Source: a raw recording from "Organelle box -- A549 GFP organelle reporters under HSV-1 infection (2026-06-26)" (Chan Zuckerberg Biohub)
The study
Live A549 human lung adenocarcinoma cells, each well carrying one GFP-tagged organelle marker, are left uninfected or infected with mCherry-tagged herpes simplex virus 1 (HSV-1) at MOI 3 and imaged on a spinning-disk confocal.

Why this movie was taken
It is one of 32 infected fields (wells B5, C5) for this marker, with 9 uninfected fields (well A5) for comparison; it was not chosen for what it shows and may be uneventful. This field is from infected well C5. Four panels: top left, GFP-G3BP1 (a marker for stress granules), maximum projection that may not span the cells' whole depth; top right, label-free phase, one plane; bottom left, the virus's mCherry, which fills infected cells, one plane; bottom right, Hoechst (DNA), one plane. There are 7 frames, at 0, 3, 6, 9, 12, 15 and 18 h after virus was added; 0.352 µm per pixel. Cells can move, divide or detach unseen between frames. Contrast is fixed, with gamma 0.7 on fluorescence, and the brightest parts can saturate. Bleaching, drift and focus are uncorrected. Fields of one well may overlap.

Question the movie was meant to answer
Over 18 h after virus is added, do the G3BP1 signal, viral mCherry, DNA stain and cell shape change, and if so when and in which cells?

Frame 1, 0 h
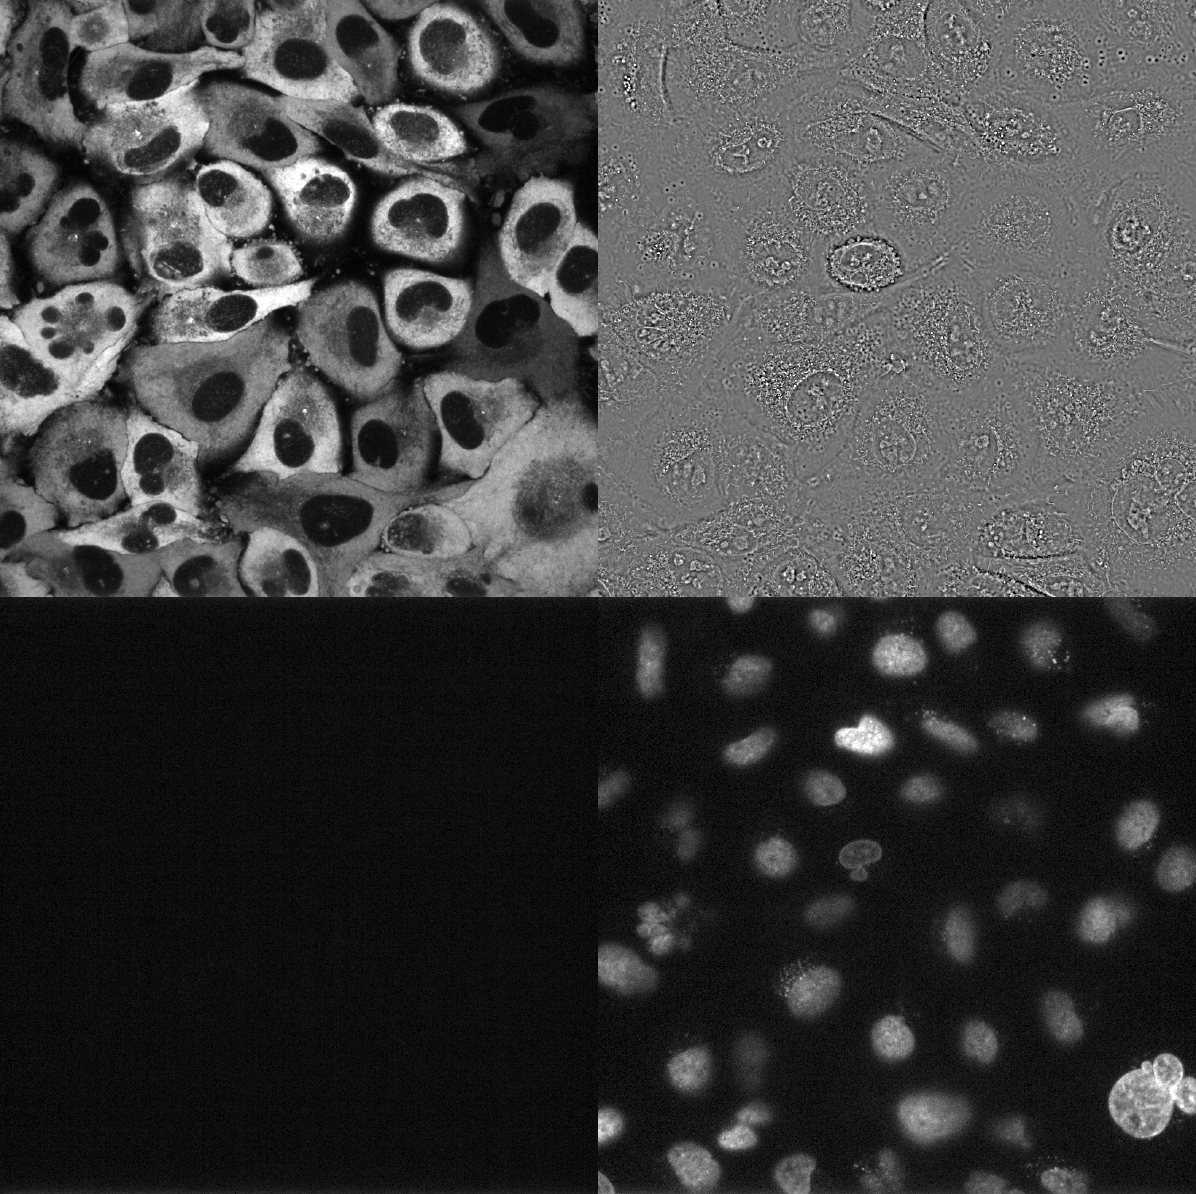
These A549 lung cells form a nearly confluent epithelial sheet at rest, with G3BP1 spread through the cytoplasm and kept out of the nuclei, which appear as dark holes. G3BP1 is an RNA-binding protein that works as a stress switch: in other studies, when kinases such as PKR phosphorylate eIF2α and initiation stalls, mRNA released from ribosomes binds G3BP1 and the two condense into stress granules. HSV-1 makes double-stranded RNA that can trigger PKR, but it also carries countermeasures, including ICP34.5, Us11 and the vhs RNase, that usually keep granules from building up. The experiment therefore asks whether G3BP1 condenses or stays dispersed as infection proceeds.

No cell yet shows viral mCherry, as expected when virus has only just been added and its genes have had no time to be expressed. A few cells hold one or two bright perinuclear specks, too sparse to suggest a general stress response. G3BP1 level differs markedly between neighbours, probably from uneven tag expression, so each cell is best compared with itself. Most nuclei are smooth ovals, but several cells carry lobed or multiple small nuclei, likely from faulty divisions in this aneuploid cancer line. These predate any viral effect and must not be read later as infection damage.

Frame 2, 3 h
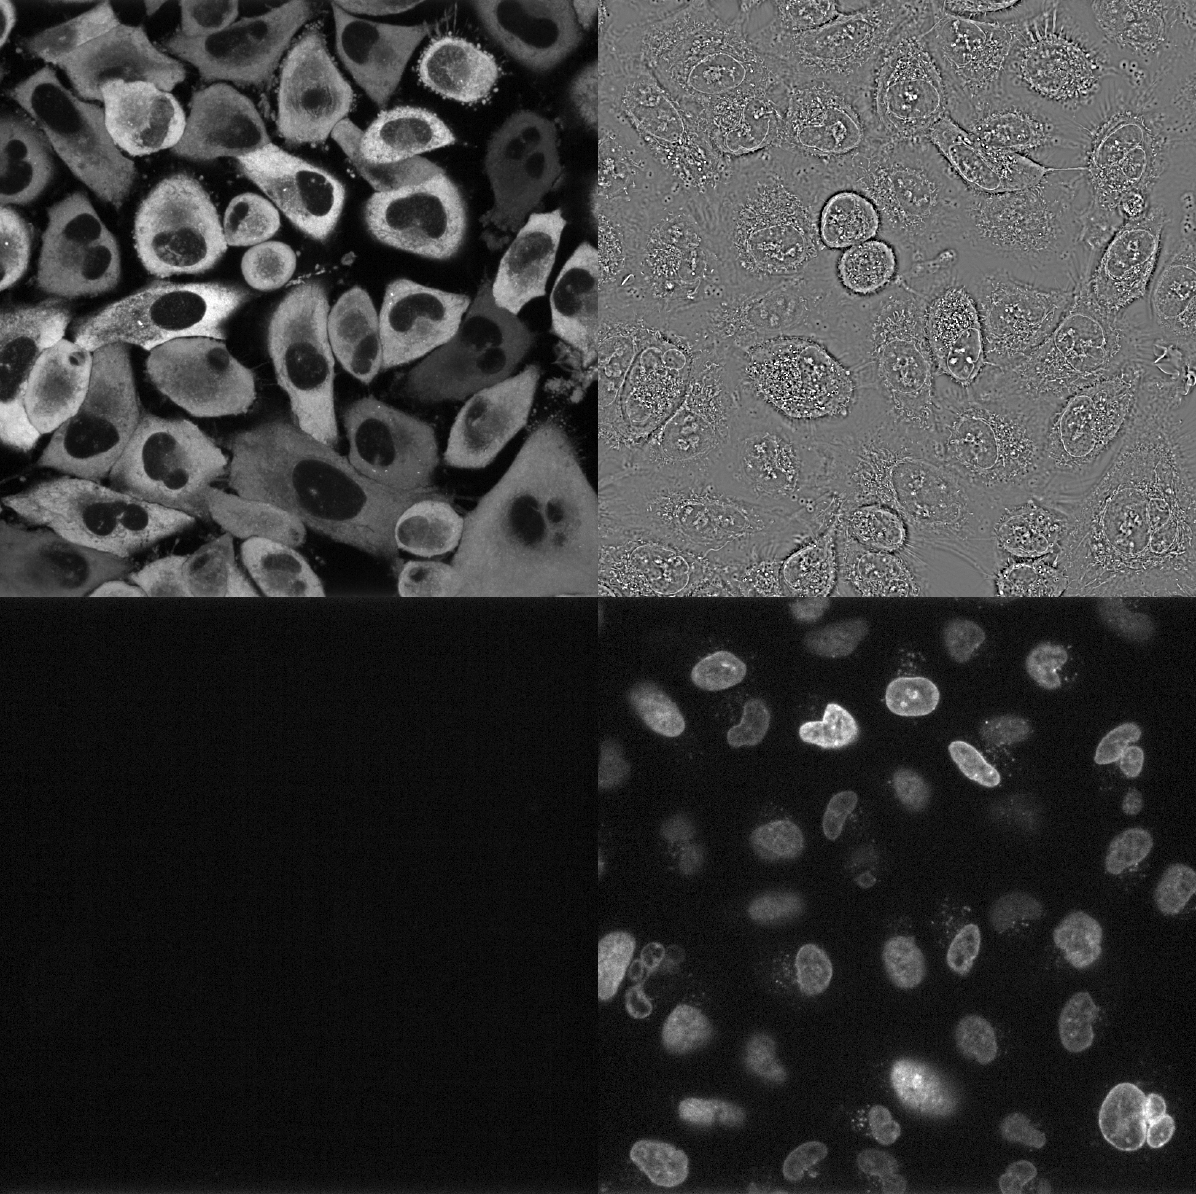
Over the first 3 h the epithelial sheet loosens: many cells pull in their edges and narrow, so cell cover falls from about 88% to 79% of the field and gaps open, bridged by thin, retraction-fibre-like processes, while several cells round up. The two rounded cells touching near the centre are probably not fresh daughters, since two neighbours with separate nuclei already lay there. Three uninfected fields spread and gained cover over the same hours, so ordinary motility or handling alone is an unlikely cause and early HSV-1 effects on cytoskeleton and adhesion are more plausible. The comparison is imperfect, because those fields began sparser and one field of the other infected well had not yet retracted.

No cell shows viral mCherry, so reporter expression remains undetectable, which does not rule out entry or early transcription. G3BP1 stays dispersed in the cytoplasm. One cell below the centre has a few tiny specks around its nucleus, too few and small to call a stress-granule response. Several nuclei show crisper rims, but the single-plane focus differs, so chromatin displacement by the virus cannot be inferred yet.

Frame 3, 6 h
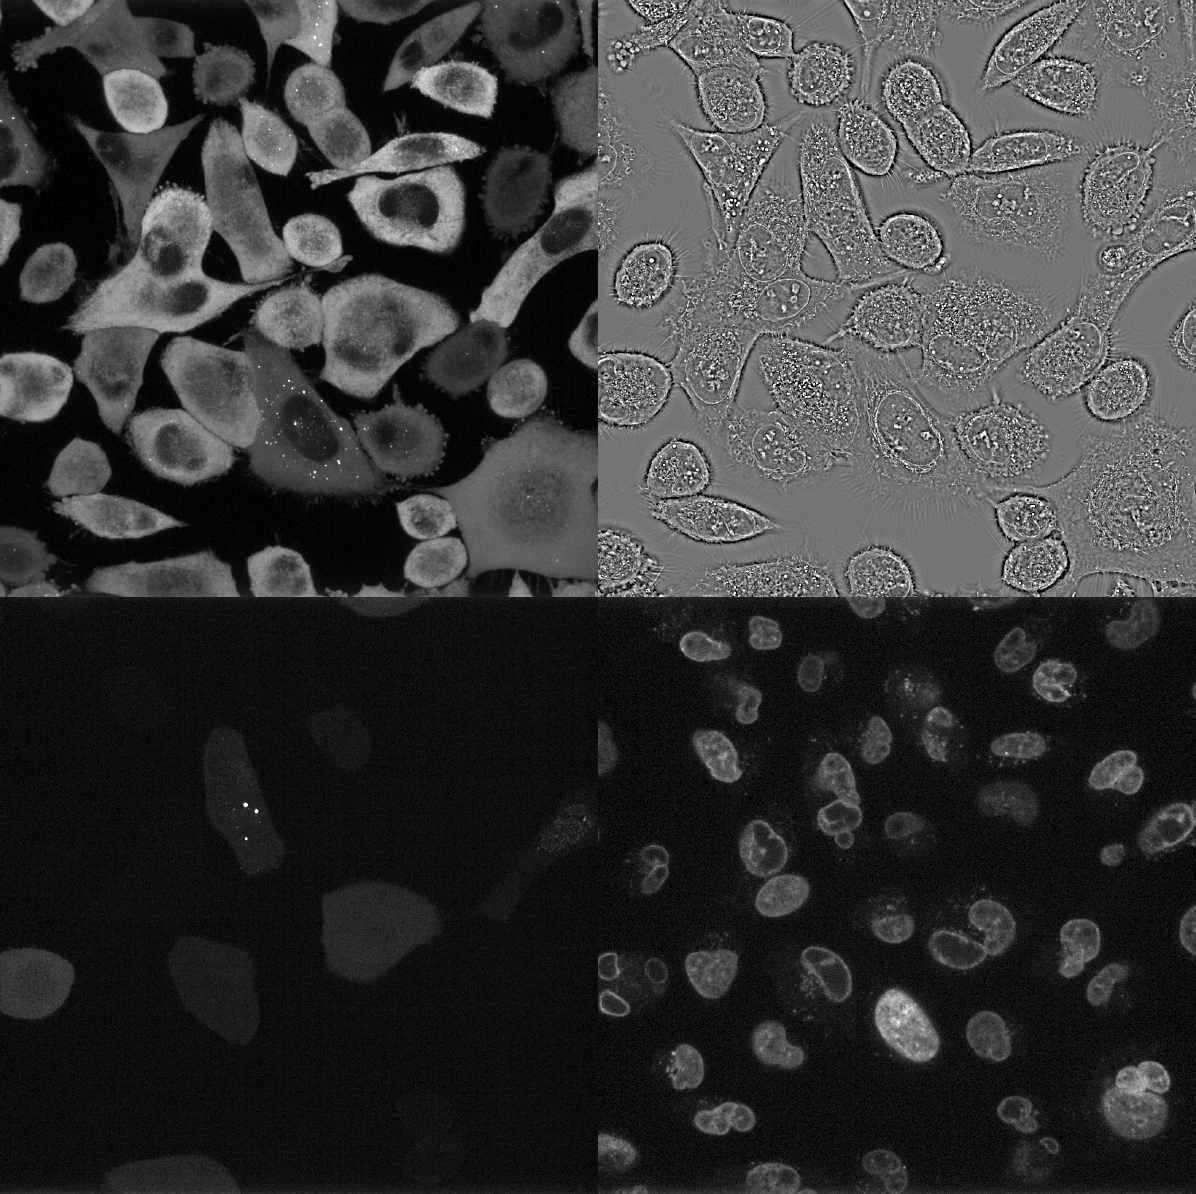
HSV-1 has begun expressing its genes by 6 h, but unevenly: a minority of cells now carry weak mCherry, strongest in a rounded cell at the left edge. Even at MOI 3, cells differ in viral dose and pace, so unlabelled neighbours may be infected but lagging. One elongated cell holds three bright mCherry spots over its lobed nuclei, possibly viral protein assemblies or aggregates. Several mCherry-positive cells have nuclei with pale interiors and sharp chromatin rims, consistent with replication compartments pushing host chromatin outward.

G3BP1 condenses clearly in one large cell below the centre, which was nearly smooth at 3 h and now has dozens of puncta resembling stress granules; a rounded cell above the centre has smaller specks. Both lack detectable mCherry, whereas clearly mCherry-positive cells keep G3BP1 mostly dispersed. Another infected field also has several granule-bearing cells at 6 h, when hardly any express mCherry. This fits viral suppression, but cannot establish it.

Two cells above and left of that large cell, separated by a gap at 3 h, now share continuous G3BP1-filled cytoplasm before any mCherry, suggesting early fusion, though overlap is possible. Retraction and rounding continue with or without mCherry, while uninfected fields keep spreading.

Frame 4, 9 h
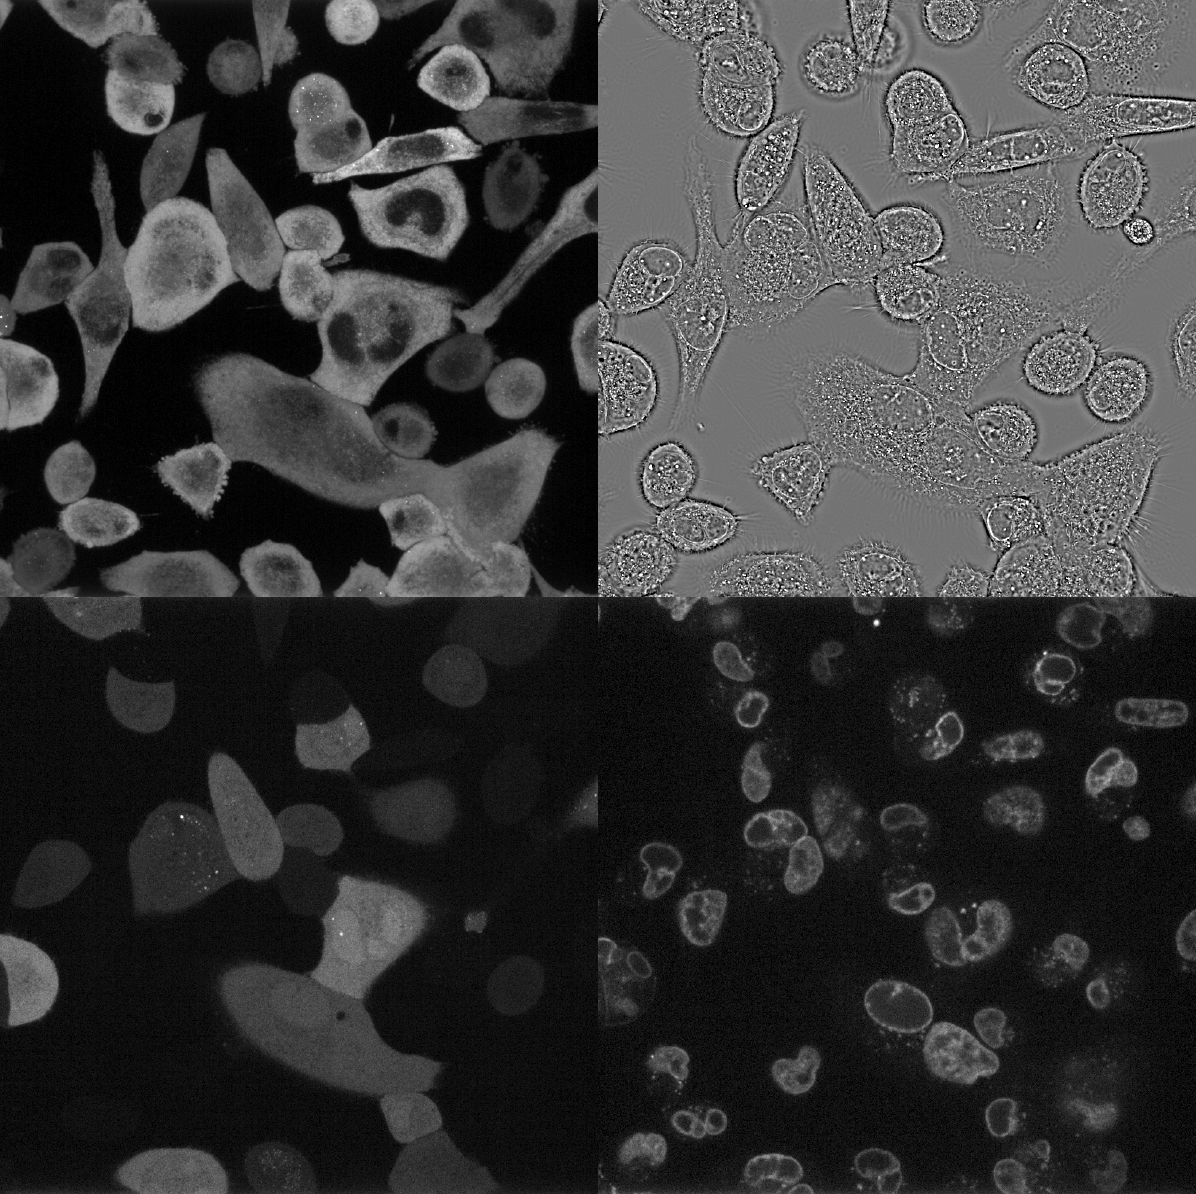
HSV-1 gene expression spreads and strengthens between 6 and 9 h: roughly half the cells now carry clear mCherry, about two thirds if faint cells are included, and the early expressers have brightened several-fold. Many probably belong to the same first wave, lagging by hours, rather than a second round. The elongated cell's three mCherry spots are gone, leaving diffuse signal, so they were transient or left the imaged plane.

The granule-bearing cell has apparently fused with its mCherry-positive neighbour. One large, evenly mCherry-filled body now holds two nuclei, one hollow with a thin chromatin rim and one coarsely mottled, and its G3BP1 is nearly smooth. Viral glycoproteins can drive such fusion, though overlap or migration remains possible. Granule loss in virus-expressing cytoplasm fits viral suppression, but spontaneous disassembly or dilution would look similar. The pair that already looked joined at 6 h has rounded into one multinucleate body, now weakly mCherry-positive with small bright mCherry foci over and beside its nuclei. Other touching cells keep sharp mCherry boundaries.

More nuclei show emptied interiors with marginated chromatin, strengthening the case for expanding replication compartments.

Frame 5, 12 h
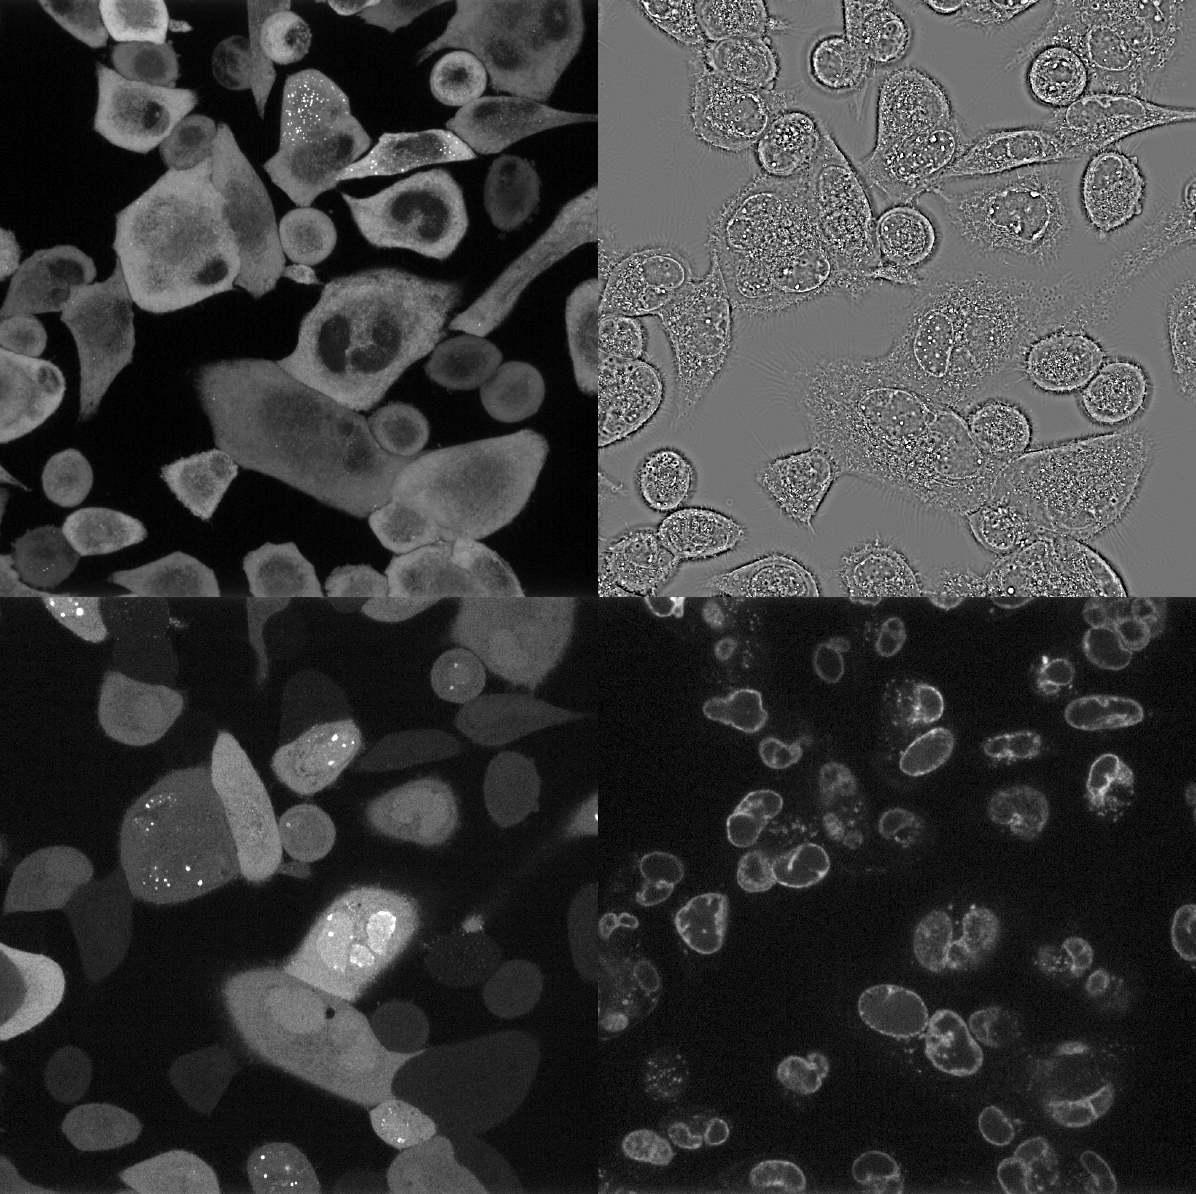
HSV-1 gene expression now reaches nearly all cells: about 95% of nuclei lie in mCherry signal above background, many of them only faintly, and several early expressers have brightened. In the strongest cell, beside the fused one, mCherry concentrates in large patches overlying the nuclei. In the large multinucleate cell, which arose from the second joined pair, the foci seen at 9 h enlarge and lie mainly over its nuclei, and other cells also hold bright foci. These could be nuclear viral assembly sites or protein aggregates; the reporter alone cannot say.

G3BP1 condenses further in another cell, above the centre, where specks already scattered at 9 h enlarge and roughly triple to dozens of bright granules. Its touching neighbour has strong mCherry and nearly smooth G3BP1. A spindle cell beside them, also weakly mCherry-positive, has coarser granules too. Granules therefore favour weak expressers, supporting viral suppression, although low expression shows they can coexist with infection. Stalled translation might instead limit mCherry.

In the fused cell, the mottled nucleus has hollowed like its partner, consistent with replication spreading there. Some cells respread and lose edge blebs, so rounding is partly reversible.

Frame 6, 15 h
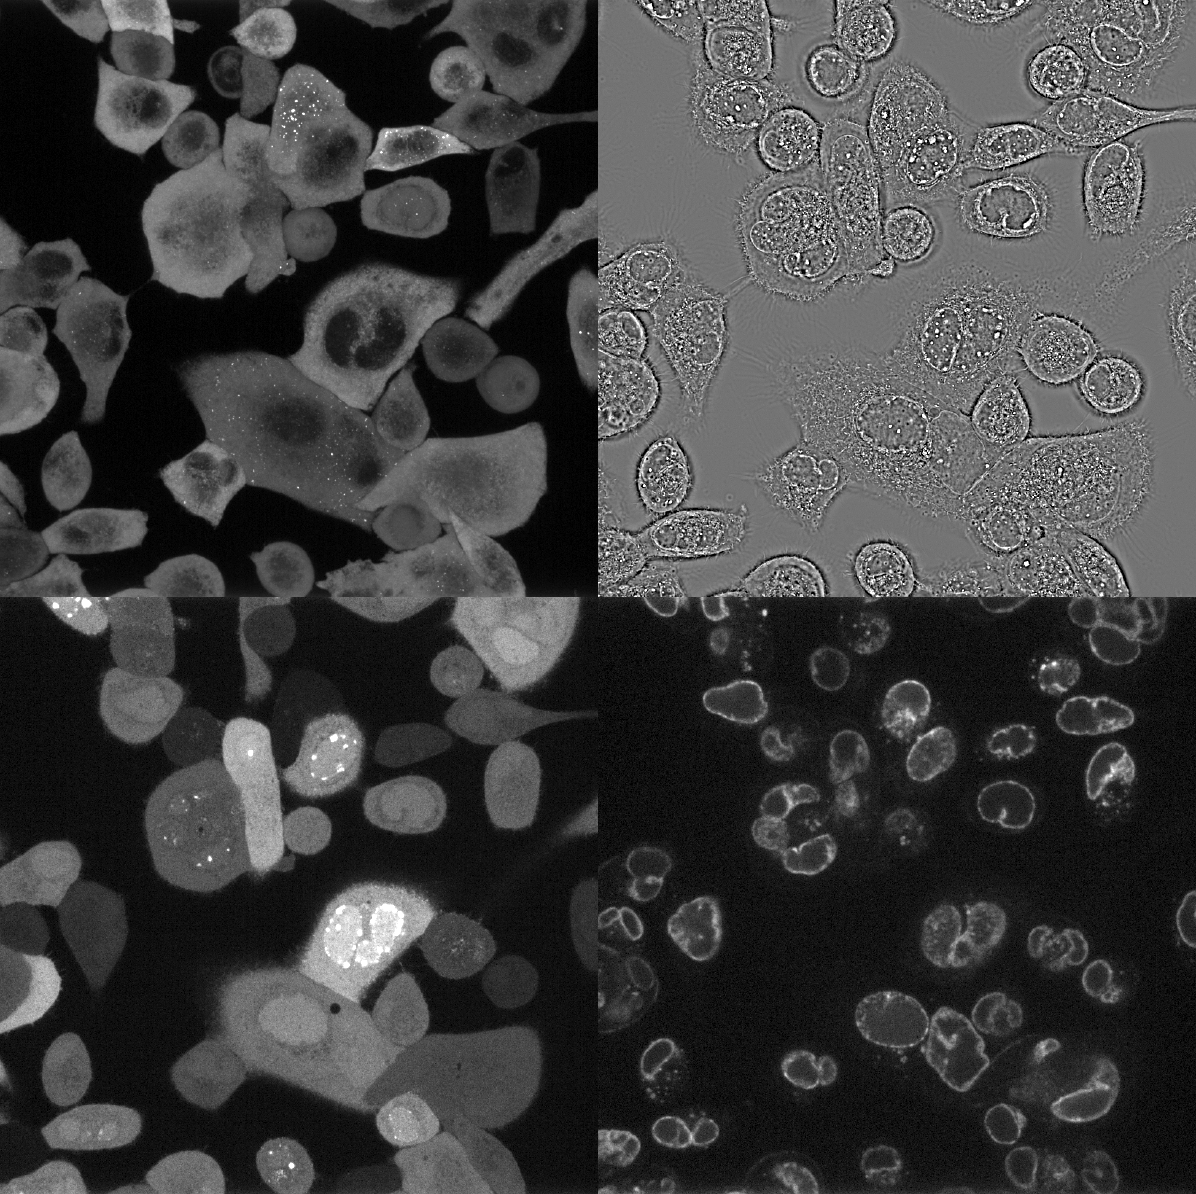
HSV-1 infection deepens mainly within cells already expressing the virus: the strongest expresser now has mCherry across both nuclear lobes, with bright clumps along their edges. A large spread cell near the top right brightens more than two-fold, and its nucleus stays brighter than its cytoplasm, as it already was at 12 h. Similar nuclear enrichment is visible in more than half of the clearly expressing cells and could reflect retained fusion protein or altered transport.

G3BP1 granules reappear in the apparently fused cell, nearly smooth at 12 h but now dotted with dozens of small puncta despite substantial mCherry. This weakens the earlier idea that strong viral expression excludes granules; suppression may be incomplete or fail late, or these may be other RNA–protein condensates. The weakly expressing cells keep their granules, and the strongest expresser still lacks them.

Right of the granule-bearing pair, one cell contracts and its mottled nucleus hollows to a chromatin rim. G3BP1 no longer appears excluded there, its nuclear region nearly matching the cytoplasm, suggesting a leakier nuclear barrier or altered transport, although cytoplasm overlying the nucleus in the projection could mimic this.

